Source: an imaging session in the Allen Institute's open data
# As a mouse grows drowsy, most somatostatin neurons in its visual cortex fade and two wake up

About twenty-five minutes into an hour of looking at pictures for water, this mouse lost interest. It stopped licking, sat still, and its pupil sank again and again to about two-thirds of its usual width. That lapse exposed a division among 35 somatostatin-expressing (Sst) inhibitory neurons in its primary visual cortex. Most of them lost two-thirds of their visual response as the pupil narrowed. Two cells, a third of a millimetre apart, did the reverse and burst together at the deepest constrictions.

The majority held a second surprise. They were almost blind to the same two of the eight pictures, however alert the mouse was. The inhibition these cells supply therefore seems to depend on two gates, one set by the picture and one by the state of the animal.

## The cells and the experiment

Other work has shown that most Sst neurons in the upper cortex collect excitation from nearby pyramidal cells and return inhibition to their dendrites. They prefer large, high-contrast stimuli. They also inhibit, and are inhibited by, interneurons that express vasoactive intestinal peptide (VIP), which prefer weak stimuli (eLife 2020, PMC7591255).

Here 35 cells carrying the calcium indicator GCaMP6f were imaged about 11 times a second, at nominal depths of 75, 150 and 225 µm, in one adult male mouse. Their brightness follows firing, though not in proportion. A natural picture appeared for a quarter of a second every three-quarters of a second, with grey in between. The mouse earned water by licking when the picture changed. It knew the eight pictures from nine earlier sessions, but this was the first day on which flashes were occasionally left out, 180 in all. Grey screens came before and after the task, and a short film closed the session.

In the first 25 minutes the mouse caught 47 of 66 changes, while also licking at 18% of ordinary repeats. After minute 34 it never licked again and let 156 changes pass. It ran for under 2% of the task, so arousal varied here almost without locomotion.

Twenty-nine cells were excited by at least one picture. Of these, 22 rose and fell together from flash to flash, and I call them the chorus. Each correlated with the rest of the group at 0.30 to 0.77, even after its picture preferences were discounted. Three sets of two cells stood apart: a low-arousal pair, two cells that favoured a picture the chorus ignored, and two "gap cells" active between pictures. The remaining seven of the 35 had weak or mixed responses. These groups describe activity and were drawn after seeing the data. They are not proven cell types, and a few percent of the cells this genetic label marks are really fast-spiking interneurons (Frontiers in Neural Circuits 2013, PMC3857604).

## Two cells burst at the bottom of arousal

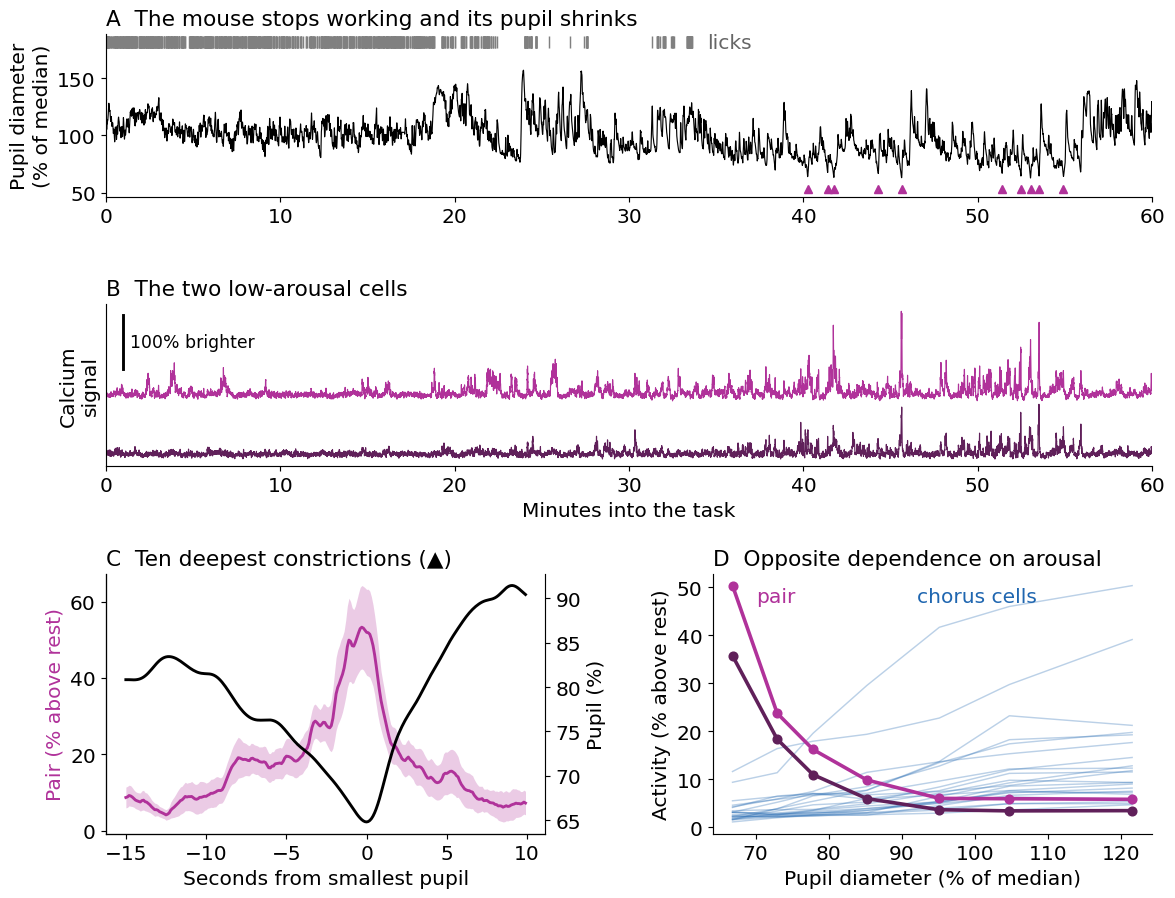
The two low-arousal cells lay about 320 µm apart in the deepest plane. When the pupil was wider than its median, they glowed only about 3% and 6% above their resting brightness. When it fell below about 70% of the median, which happened for just 45 seconds in total, they averaged 36% and 50% above rest. The relation was flat across ordinary pupil sizes and steep at the low end (panel D). All five of the pair's largest bursts came when the pupil was in its smallest 1% of the hour.

Around the ten deepest constrictions, the pair built up over about eight seconds and peaked within half a second of the smallest pupil. Its activity had more than halved two seconds later, as the pupil reopened (panel C). Not every constriction brought a large burst, and four of the ten brought only modest activity.

During the drowsy stretch, minutes 34 to 56, the two cells correlated with each other at 0.78, up from 0.31 while the mouse worked. Their correlations with pupil size were −0.46 and −0.43. No other cell went below about −0.1, and shifting the pupil record in time never gave less than −0.2.

Both cells also responded to pictures. With the pupil near 80% of its median, they averaged 11% and 17% above rest during the six pictures that drove the chorus, but only 4% and 2% on a grey screen. The pupil never fell much further on grey, so whether the bursts need visual input is unknown.

The brain shifted sideways by a micrometre or two as arousal changed, but this does not account for the bursts. At a matched sideways position the pair averaged 35% above rest with a very small pupil and 6% with a wider one. Averaged over the five largest bursts, the two cells brightened by 63% and 107% with the surrounding glow removed, while their nine neighbours in the plane stayed within 13% of rest.

A rare Sst type is known to follow arousal this way. Sst neurons that also express chondrolectin are active at low arousal, mostly silent at high arousal, and more correlated with one another when arousal is low. They send axons across the cortex, and activating them promotes synchronised activity and sleep (Nature 2026, PMC13645642). My guess is that the pair belongs to this type and was following brief slides towards sleep. Against that, the type makes up under 1% of cortical inhibitory neurons, so two in this small sample would be lucky. There was no molecular marker or electrical recording to confirm either the identity or the sleep.

## The chorus has two gates

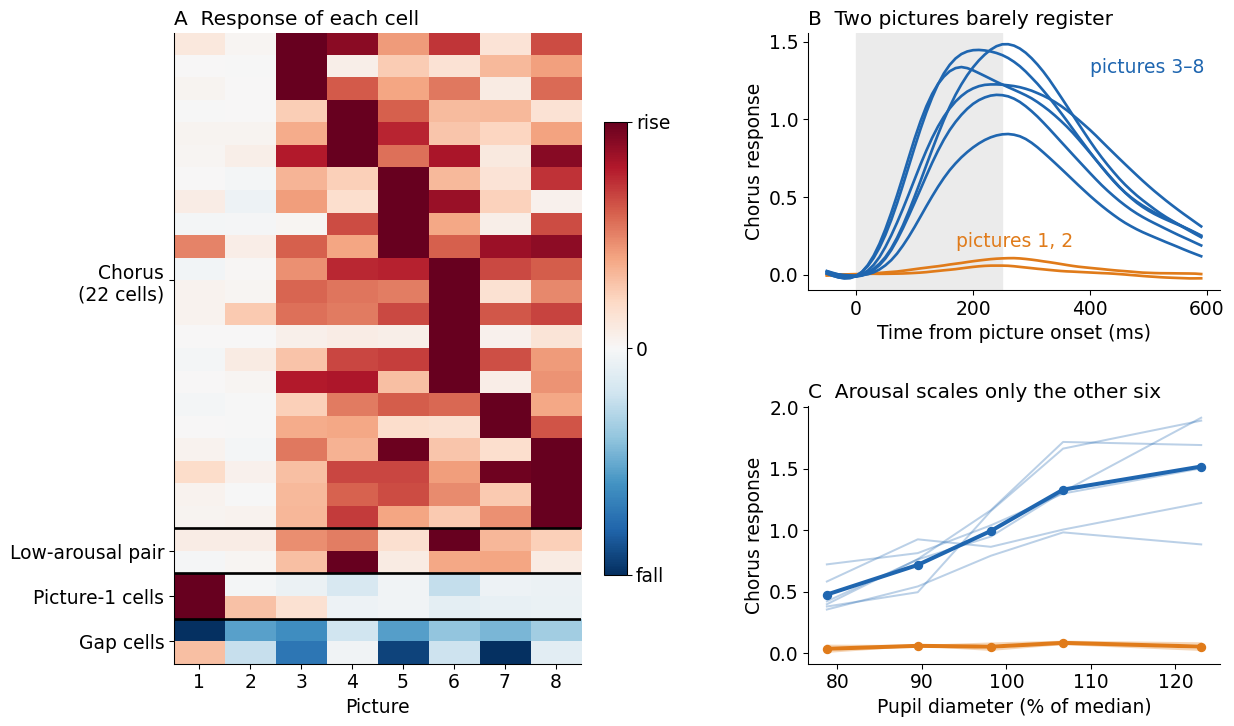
**The chorus ignores two of the eight pictures.** Pictures 1 and 2 evoked only 6% of the response to the other six (95% interval 4 to 7%). They were the two weakest pictures for 20 of the 22 chorus cells, and for both cells of the low-arousal pair. The blind spot held at all three depths, in both halves of the hour, and with the eye turned to either side. The glow of Sst processes between the cell bodies showed it too, at 17%, so it extends beyond the few cells sampled.

Among the six effective pictures the cells went their own ways. Each of the six was the favourite of at least two cells, and the preferences of different cells were essentially unrelated (mean correlation 0.04). The chorus thus agrees on whether to respond but divides up which picture it responds to most. Its pattern on a single flash identified which of the six was on the screen 73% of the time in held-out trials, against about 17% by chance.

This patch of cortex was not simply unresponsive to picture 1. Two other cells, one in the deepest plane and one, possibly a dendrite, in the shallowest, responded to it far more than to anything else, in both halves of the session. Neither shared the chorus's fluctuations.

The probable cause lies in the pictures. If pictures 1 and 2 place little contrast over this part of the visual field, they may fail to recruit the broad pool of pyramidal cells that Sst neurons need, and VIP cells could then hold the chorus down. This is a guess, because the pictures themselves were not available to examine. Even the effective pictures left room to spare. The best moment of the closing film drove the median chorus cell three times as high as its best picture, although longer stimulation and a wider pupil both favoured the film.

**Arousal triples the response to the other six.** From the narrowest to the widest fifth of pupil sizes, the chorus's response grew 3.2-fold (interval 2.8 to 3.6), and it grew in all 22 cells. Responses to pictures 1 and 2 stayed near zero throughout (panel C), so arousal multiplied the visual drive and could not replace it. The chorus also became more informative, with identification of the picture rising from 57% to 82%.

This was not fatigue or fading of the indicator. Taking the session's average response as 1, the chorus gave 1.31 while the mouse worked and 0.63 in the drowsy stretch. It returned to 1.26 in the last four minutes, when the pupil widened again although the mouse never resumed licking. The chorus therefore followed alertness even without participation in the task.

The effect stayed about threefold when the mouse was neither running nor licking, and also when its gaze was central. It was unchanged after dropping cells that might overlap with another, and the cells' resting brightness did not vary with the pupil. Arousal does come as a package, however. Quick shifts of gaze fell from 3.4 to 0.4 a minute in the drowsy stretch. About 60% of the pupil's effect remained after allowing jointly for gaze, licking, running, brain movement, elapsed time and repetition.

The cells also moved before the pupil did. After licking had ended, an unusually large chorus response best predicted the pupil about 0.75 seconds later (correlation 0.29, against at most 0.08 for time-shifted records). That order argues against a wider pupil boosting the cells merely by admitting more light. In other experiments, cortical acetylcholine and noradrenaline axons lead the pupil by about 0.5 and 1 second (Nature Communications 2016, PMC5105162). Acetylcholine also depolarises Sst Martinotti cells and strengthens the inhibition they relay (Nature Communications 2018, PMC6173769). A shared modulatory input is thus the likely mechanism, acting on the chorus directly or on the pyramidal cells that drive it.

## Changes, repeats and missing pictures

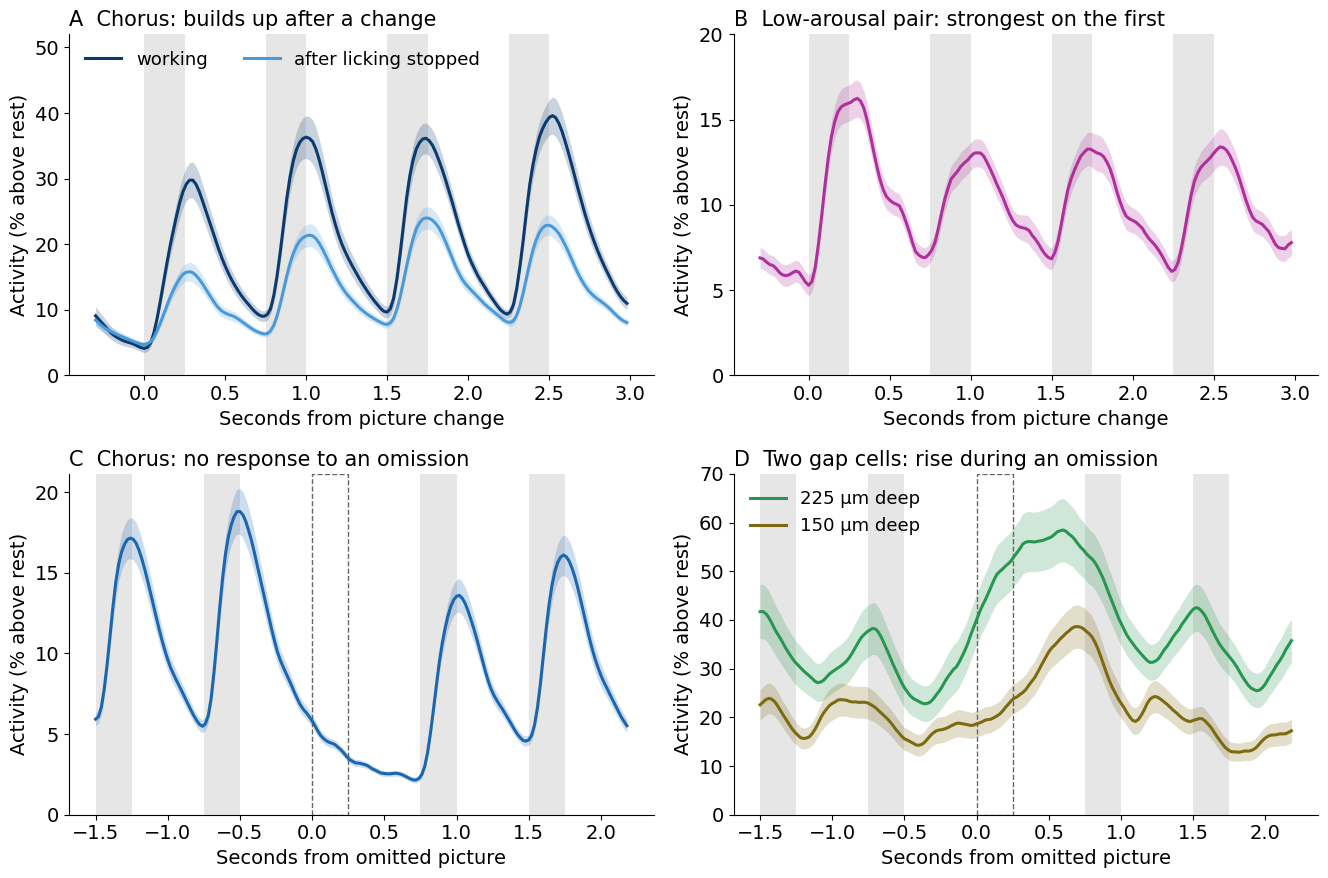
**Once the mouse disengages, the chorus responds more to a picture's second showing than to its first.** In the figure, grey bars mark pictures and the dashed box marks an omitted one. Across all 186 changes to an effective picture, the second flash evoked a 35% larger rise than the first (interval 18 to 53%), with 20 of 22 cells in that direction. The first response was also slower, reaching half its height at about 125 ms against 110 ms. The response stayed high through the fourth flash and sank back to its starting size by about the seventh.

The growth depended on state (panel A). After licking had stopped it was 37%, without reward or any widening of the pupil, and a new picture at first evoked no more than a long-repeated one. While the mouse worked it was only 8% across 47 changes, not distinguishable from none, and the first flash already evoked about 30% more than a long-repeated one. Leftover calcium did not mask the first response, since the growth also appeared when the preceding picture had left the chorus silent.

The low-arousal pair again did the opposite. Its two cells responded 1.8 and 2.1 times as strongly to the first showing as to the second. On that first showing they reached half height at 90 to 95 ms, some 30 ms ahead of the chorus. Two cells singled out by their relation to the pupil thus differed from the chorus on a separate property, which strengthens the case that they are another kind of neuron.

Excitatory synapses onto typical Sst cells are known to strengthen with repeated use, which delays the inhibition these cells produce (Journal of Neuroscience 2023, PMC10601374). Such strengthening could carry over from one flash to the next. Alternatively, a change may briefly recruit another interneuron that restrains the chorus. The glow of Sst processes responded equally to the two flashes, however, so Sst inhibition as a whole may not grow.

**The picture sets the timing more than the cell does.** On repeated flashes, chorus responses reached half height at a median of 105 ms. Pictures 5 and 8 drove the group about equally hard, yet it rose in 120 ms for the first and 80 ms for the second. In held-out trials, the identity of the picture explained 29% of the variation in timing, the identity of the cell 10%, and depth 1%. There was no sign of a wave passing from deep to shallow cells. The simplest reading is that the cells wait on a common excitatory pool, which some pictures ignite faster than others. These times are averages over many flashes, each sampled only every 93 ms, so the differences are more trustworthy than the absolute values.

**Two cells fill the gaps.** When a flash was omitted, the chorus simply kept decaying (panel C). The gap cells, at 225 and 150 µm, were pushed down by most pictures and recovered during the grey. An omission let them keep climbing, to 56% and 35% above rest, against 38% and 18% at the end of an ordinary gap (panel D). A third, faint cell showed a much smaller rise. The gap cells did this in the first third of the omissions the mouse had ever seen, and still did it after licking had stopped. Like the chorus, both were far more active when the pupil was wide.

This resembles the ramping of VIP cells between familiar pictures and through omissions (eLife 2020, PMC7043888), here in cells labelled as Sst. It need not signal a violated expectation. At matched pupil size, the shallower cell was just as active on a prolonged grey screen, at 37% above rest, so release from suppression is enough to explain it. The deeper cell doubled its grey-screen level of 27%, which leaves room for something more. Inhibition from the chorus is one candidate for the suppression. It cannot be the whole story, because the deeper cell also dipped after the two pictures the chorus ignored.

## The chorus does not announce a lick

The mouse's many premature licks allow the same picture to be compared with and without an action. On 117 repeats that drew a lick, the chorus's early response, measured before the tongue reached the spout, differed from that on other repeats by 2% of an average response. The uncertainty was about 14% either way. Its activity in the preceding gap did not predict the lick either. The pupil was slightly smaller before these licks, but that difference vanished once time since the previous lick was allowed for. The 39 caught and 13 missed changes to effective pictures also evoked similar early responses, though a difference of half an average response could have gone unseen.

The effects came with the act or after it. The chorus's response to the next flash was larger by about a quarter of an average response, and one gap cell brightened by about 19% of its resting level as licking began. Both fit a pulse of arousal that accompanies movement.

Behaviour and the chorus parted ways in two further respects. The mouse licked at 38% of the flashes that followed an omission, twice its usual rate, as though the returning picture were new. The chorus gave that flash a roughly ordinary response. The mouse also caught 8 of 14 changes to the two pictures the chorus ignored, against 39 of 52 changes to the others. Those counts are too small to exclude some cost, and the chorus falling silent could itself be informative, but a burst from these cells was not required for a correct lick.

## What this suggests about the circuit

In this one patch of one mouse, the main Sst population behaved like a gauge of visual drive multiplied by alertness. It was strongest a few repeats after a change and showed no detectable sign of the coming decision. A few other cells under the same genetic label were active just where the chorus was weak: during a picture it ignored, between pictures, and at the lowest arousal. If they inhibit different targets, a change of scene or state would redirect Sst inhibition as well as alter its amount. That remains a conjecture, since neither the targets nor the inhibition itself were recorded.

